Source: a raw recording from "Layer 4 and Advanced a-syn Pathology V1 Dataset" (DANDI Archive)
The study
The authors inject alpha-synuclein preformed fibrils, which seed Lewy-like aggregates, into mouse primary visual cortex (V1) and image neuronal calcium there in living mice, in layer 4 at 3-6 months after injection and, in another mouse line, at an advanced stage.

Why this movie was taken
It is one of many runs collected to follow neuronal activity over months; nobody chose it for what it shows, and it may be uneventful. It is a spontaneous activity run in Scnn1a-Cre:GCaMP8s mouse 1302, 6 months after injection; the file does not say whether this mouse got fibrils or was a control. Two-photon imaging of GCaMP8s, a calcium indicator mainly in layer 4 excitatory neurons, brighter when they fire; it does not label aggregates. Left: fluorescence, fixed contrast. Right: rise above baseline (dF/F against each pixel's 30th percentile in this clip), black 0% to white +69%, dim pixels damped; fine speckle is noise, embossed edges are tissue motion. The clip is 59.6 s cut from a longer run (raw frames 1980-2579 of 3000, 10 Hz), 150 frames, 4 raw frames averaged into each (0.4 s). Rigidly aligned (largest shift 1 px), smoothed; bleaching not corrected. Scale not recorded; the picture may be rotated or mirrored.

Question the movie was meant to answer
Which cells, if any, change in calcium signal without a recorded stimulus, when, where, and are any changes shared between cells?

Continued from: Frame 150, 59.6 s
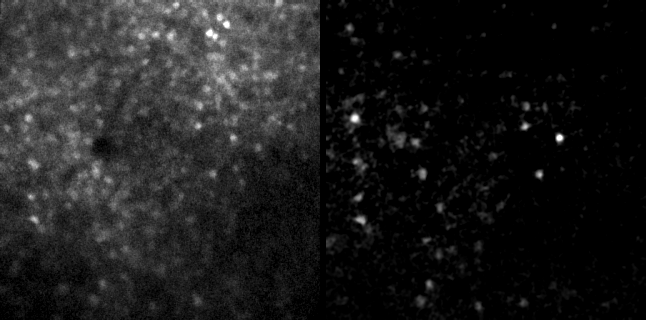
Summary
Layer 4 excitatory neurons receive thalamic and recurrent input. When they spike, calcium enters and GCaMP8s brightens; the signal falls as calcium is cleared. Here activity passed between small, changing sets of neurons, mostly as brief transients, with some bouts lasting several seconds. Of about 140 neurons that fired clearly at least once, typically 7% were active at any moment and at most about 19% (near 48.8 s).

At 0.0 s few cells were raised. Activity then rose beside the bright cluster and beyond the vessel by 9.2 s, and scattered neurons in both regions were active at 14.8 s. A neuron at the dim tissue's border burst at 22.4 s and stayed intense to about 26.0 s; a different border neuron was active from 25.2 s and intense from 28.4 to about 32.4 s, overlapping a mid-field pair (30.0 s). Compact groups rose together in mid-field at 35.2-36.4 s and beside the vessel at 44.8 s. A close pair rose together at 43.6 s and stayed high at 44.4 s. Activity then moved along the dim border and beyond the vessel, and was still turning over at 59.6 s. Several neurons fired again after silences of many seconds, including a border cell active near 47-48, 54 and 59 s. The flickering haze was mostly a field-wide brightness change: it altered bright and dim tissue by similar fractions, scaled the contrast of silent structures, and rose and fell equally fast. The patch around the vessel at 44.4-45.2 s was regional and is better read as local neuropil.

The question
The movie answers much of this. Individual neurons clearly change without a recorded stimulus, across the bright-cluster side, mid-field, vessel surroundings and dim border, from 0.0 to 59.6 s. Isolated strong somata at 30.0 and 59.6 s show this best, because they stand out while the haze is low. Some changes look shared locally: the mid-field group (35.2-36.4 s), the close pair (43.6-44.4 s) and about six cells beside the vessel (44.8 s), the last with its own neuropil rise. Across all active cells the sharing is weak. Pairwise correlations average only about 0.02-0.04, above time-shifted chance except across the longest distances, but close pairs are not clearly more correlated than randomly placed ones. No more than six neurons started within one 0.4 s frame, within chance, so there is no population volley; the same count does find group onsets beyond chance in another run of this mouse. One minute is short for such statistics. The movie cannot show any effect of fibrils or arousal.

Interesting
1. The close pair rose together at 43.6 s, but by 47.2 s only one was strong again. This could mean shared input with separate spiking thresholds. Confidence in the divergence is high, in the cause low. Test: neuropil-corrected event correlations against shuffled data over the full run, then paired recordings in slices.

2. Some neurons stayed raised for several seconds, such as the second border cell at 28.4-32.4 s. This probably reflects repeated spiking, from sustained input or altered excitability; slow calcium clearance is an alternative. Confidence is moderate. Test: cell-attached recording during imaging, with pupil and running tracked, in fibril and control mice.

3. Of the four brightest somata in the cluster, two fired clear transients (for example 0.0-2.4 s and 12.0-15.0 s), while the other two stayed bright with little dF/F. The quiet two may express more indicator, hold high calcium or be unhealthy; near-continuous firing would also raise their percentile baseline. Confidence in their small dF/F is fairly high, although the fluorescence display saturates on them; confidence in any cause is low. Test: imaging the same cells across months, calcium-lifetime imaging with a suitable sensor, and later staining for phosphorylated alpha-synuclein and indicator level.

